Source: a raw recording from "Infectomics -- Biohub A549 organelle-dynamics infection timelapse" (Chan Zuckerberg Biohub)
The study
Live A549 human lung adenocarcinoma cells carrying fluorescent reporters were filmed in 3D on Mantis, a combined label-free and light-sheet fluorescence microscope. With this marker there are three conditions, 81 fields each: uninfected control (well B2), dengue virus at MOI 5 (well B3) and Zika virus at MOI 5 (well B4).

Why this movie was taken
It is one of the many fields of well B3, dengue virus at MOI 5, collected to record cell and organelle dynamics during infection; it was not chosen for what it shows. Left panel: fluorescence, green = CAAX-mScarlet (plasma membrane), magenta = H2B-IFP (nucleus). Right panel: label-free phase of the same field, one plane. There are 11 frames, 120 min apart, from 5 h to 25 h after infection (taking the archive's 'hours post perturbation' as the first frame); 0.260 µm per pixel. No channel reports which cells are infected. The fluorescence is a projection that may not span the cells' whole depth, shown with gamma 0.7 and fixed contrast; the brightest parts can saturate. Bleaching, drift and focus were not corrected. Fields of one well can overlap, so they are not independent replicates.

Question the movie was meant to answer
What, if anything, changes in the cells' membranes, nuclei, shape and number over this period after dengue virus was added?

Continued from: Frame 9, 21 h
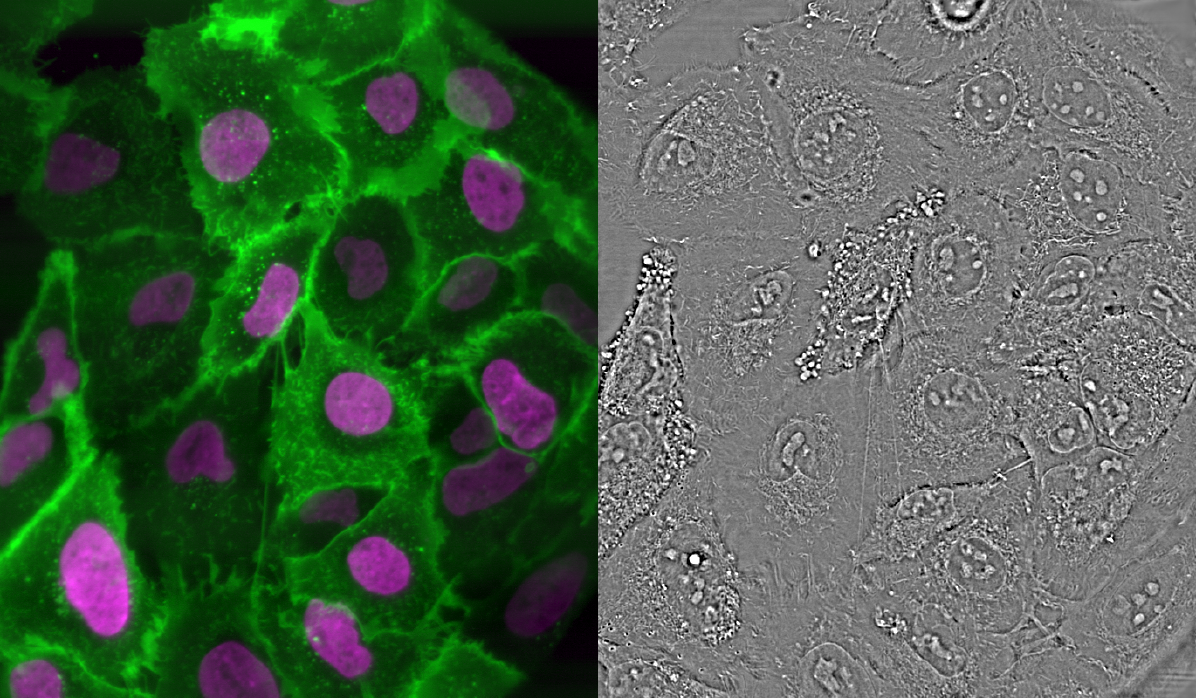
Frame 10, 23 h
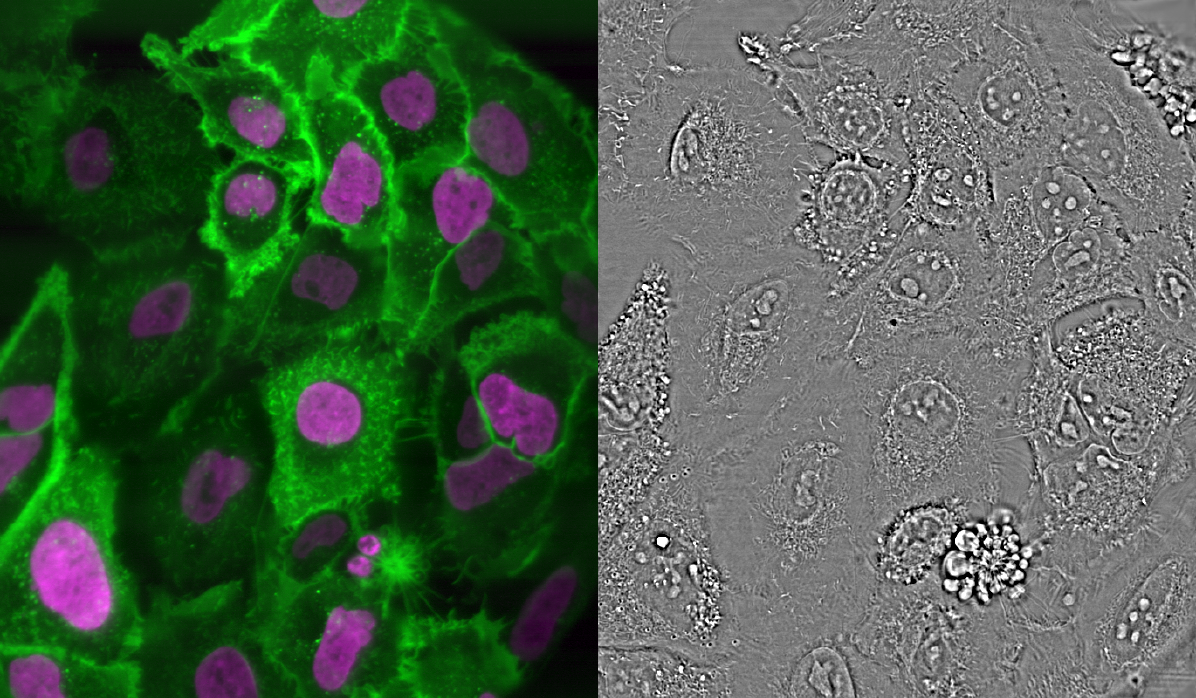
A cell below the central one has died, the first death clear in this movie. Its intact nucleus at 21 h has been replaced by two small, dense H2B spheres beside a cluster of refractile blebs, while CAAX-labelled fibres radiate from the contracted remains. Collapsed chromatin plus blebbing fits apoptosis, in which caspases dismantle the nucleus and actomyosin drives blebbing; late mitosis would not give this fragmented body. Dengue can trigger apoptosis, but a single death does not establish it as the cause. The neighbouring dim-nucleus cell has become compact and granular, yet its nucleus is intact.

Near the upper island, two nuclei have become three. The bright spread cell probably divided into the two small, matching nuclei now stacked there, and the motile rod-nucleus cell probably moved beside them, though an arrival is possible. A refractile clump at the upper-right edge lacks clear H2B and may be another dying cell or debris. About 25 intact nuclei remain: death is localised, not general.

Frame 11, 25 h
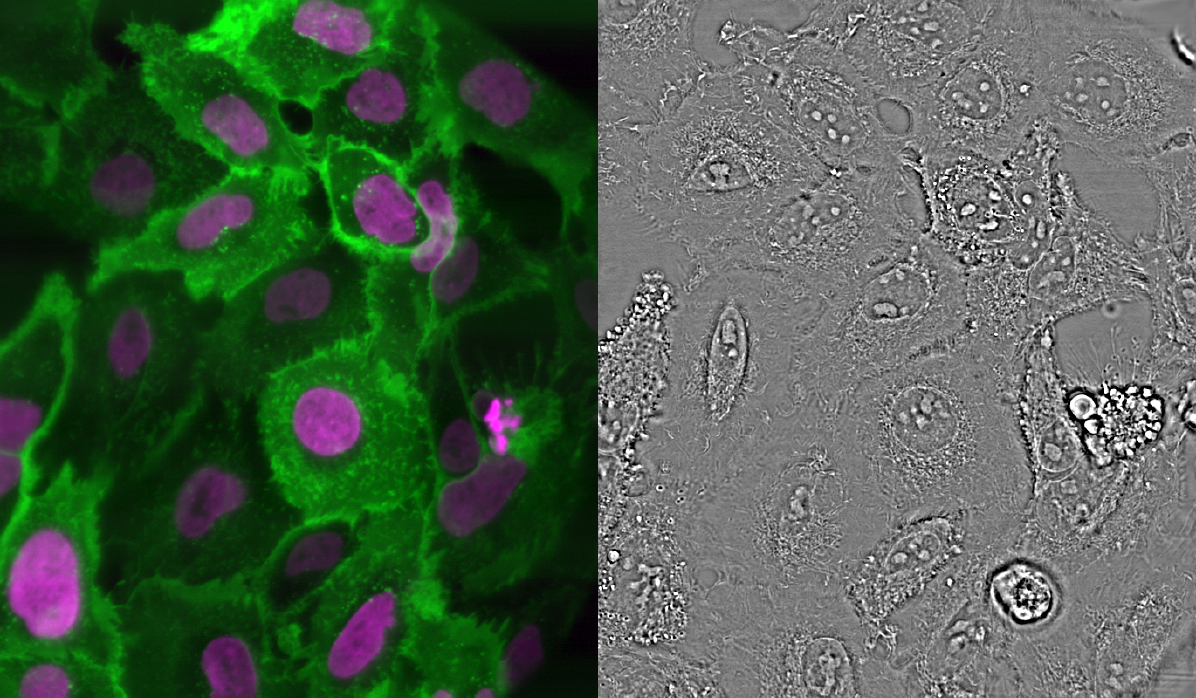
A second cell has died, again with features of apoptosis. The bright-nucleus cell at the right of the island, spread and crowded with granules at 23 h, is now a cluster of refractile blebs, its H2B collapsed into dense, irregular clumps and its retraction fibres still anchored. The two dim nuclei beside it stay intact. Remains of the first dying cell are probably the round refractile body nearby; its H2B is no longer visible. That cell's compact, granular neighbour has respread, so it was not dying.

Higher up, both presumed daughters have spread, one extending broad lamellae. Beside them, a previously oval nucleus is bent into a crescent around a compact, CAAX-rimmed cell, probably by crowding or overlap; early cell-in-cell internalisation is a weaker possibility.

About 24 intact nuclei remain. Both clear deaths fall in the last four hours, timing compatible with late dengue injury, but two events without an infection marker or control comparison cannot establish it.

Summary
A549 cells form a living sheet by balancing adhesion and contraction with crawling, spreading and division. From 5 to 13 h, loose islands tightened as cells spread lamellae into gaps, and the CAAX reporter showed ruffles, contacts and retraction fibres being continually rebuilt. Most striking rounding proved to be mitosis. The teardrop cell at 7 h held condensed chromatin and was replaced by two matching nuclei at 9 h; two more pairs appeared by 13 h. Chromosomes condensed in prophase at 15 h and separated in anaphase at 17 h, and a cell rounded into two bodies at 19 h left a probable cytokinetic bridge at 21 h. At 23 h one nucleus had become two, each with about half its H2B. Cells still crawled rapidly, one by about 60 µm from 19 to 21 h. Two cells died with blebs and collapsed chromatin, at 23 and 25 h. Most others stayed spread with intact nuclei and visible nucleoli. Dengue's cytoplasmic cycle is invisible here, so these events cannot be assigned to infected cells.

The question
This movie answers the question partly: it shows what changed, but not whether dengue caused it. Membranes and cell shapes remodelled throughout, and the sheet became more continuous (5 to 15 h). Nuclei bent, notched and recovered (15 to 21 h), with no common change across the population. Both markers dimmed, which uncorrected bleaching could explain. Visible nuclei went from about 22 to 24, peaking near 26 at 17 h; migration across the field edges makes this a poor measure of growth. About seven divisions are supported, spread from 7 to 23 h; clear death appears only at 23 and 25 h. General cytopathic collapse is absent by 25 h. Three uninfected fields also showed rounding, mitoses, notched nuclei and refractile debris, but no cell clearly collapsing with condensed, fragmented chromatin; another dengue field had one at 21 h. That hints at more late death with virus, but the fields are too few to establish it. Attribution needs an infection marker and counts across all fields.

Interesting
1. Several notched nuclei stayed paired with CAAX puncta in their hollows (11 to 21 h), and two deep deformations reversed. An uninfected field shows the same pairing, so it does not need virus. A centrosome-associated Golgi or endosome cluster may press on the nucleus; vimentin is another candidate, being needed for TGFβ-induced nuclear deformation in A549 cells [PMC11647624]. The pairing is fairly certain, its cause is not. Golgi, centrosome, vimentin and viral NS3 labels, with microtubule or myosin inhibition, would test it.

2. Some cells accumulated refractile vesicles, often gathered at their poles (9 to 25 h), and one granule-crowded cell died by 25 h. The vesicles could be lysosomes, lipid droplets, vacuoles or digested debris. Accumulation is clear, but a link to death or virus is speculative. LysoTracker, lipid dye and dengue envelope staining, with tracking of cell fate in infected and control wells, would test it.

3. The cell that died by 23 h was probably a daughter of the 15 h prophase cell, so it may have died within about 8 h of dividing. A faulty division, virus or chance could explain this; confidence is low, because the daughter was assigned by position and H2B across two-hour gaps. Faster imaging with a caspase reporter and an infection marker would separate them.

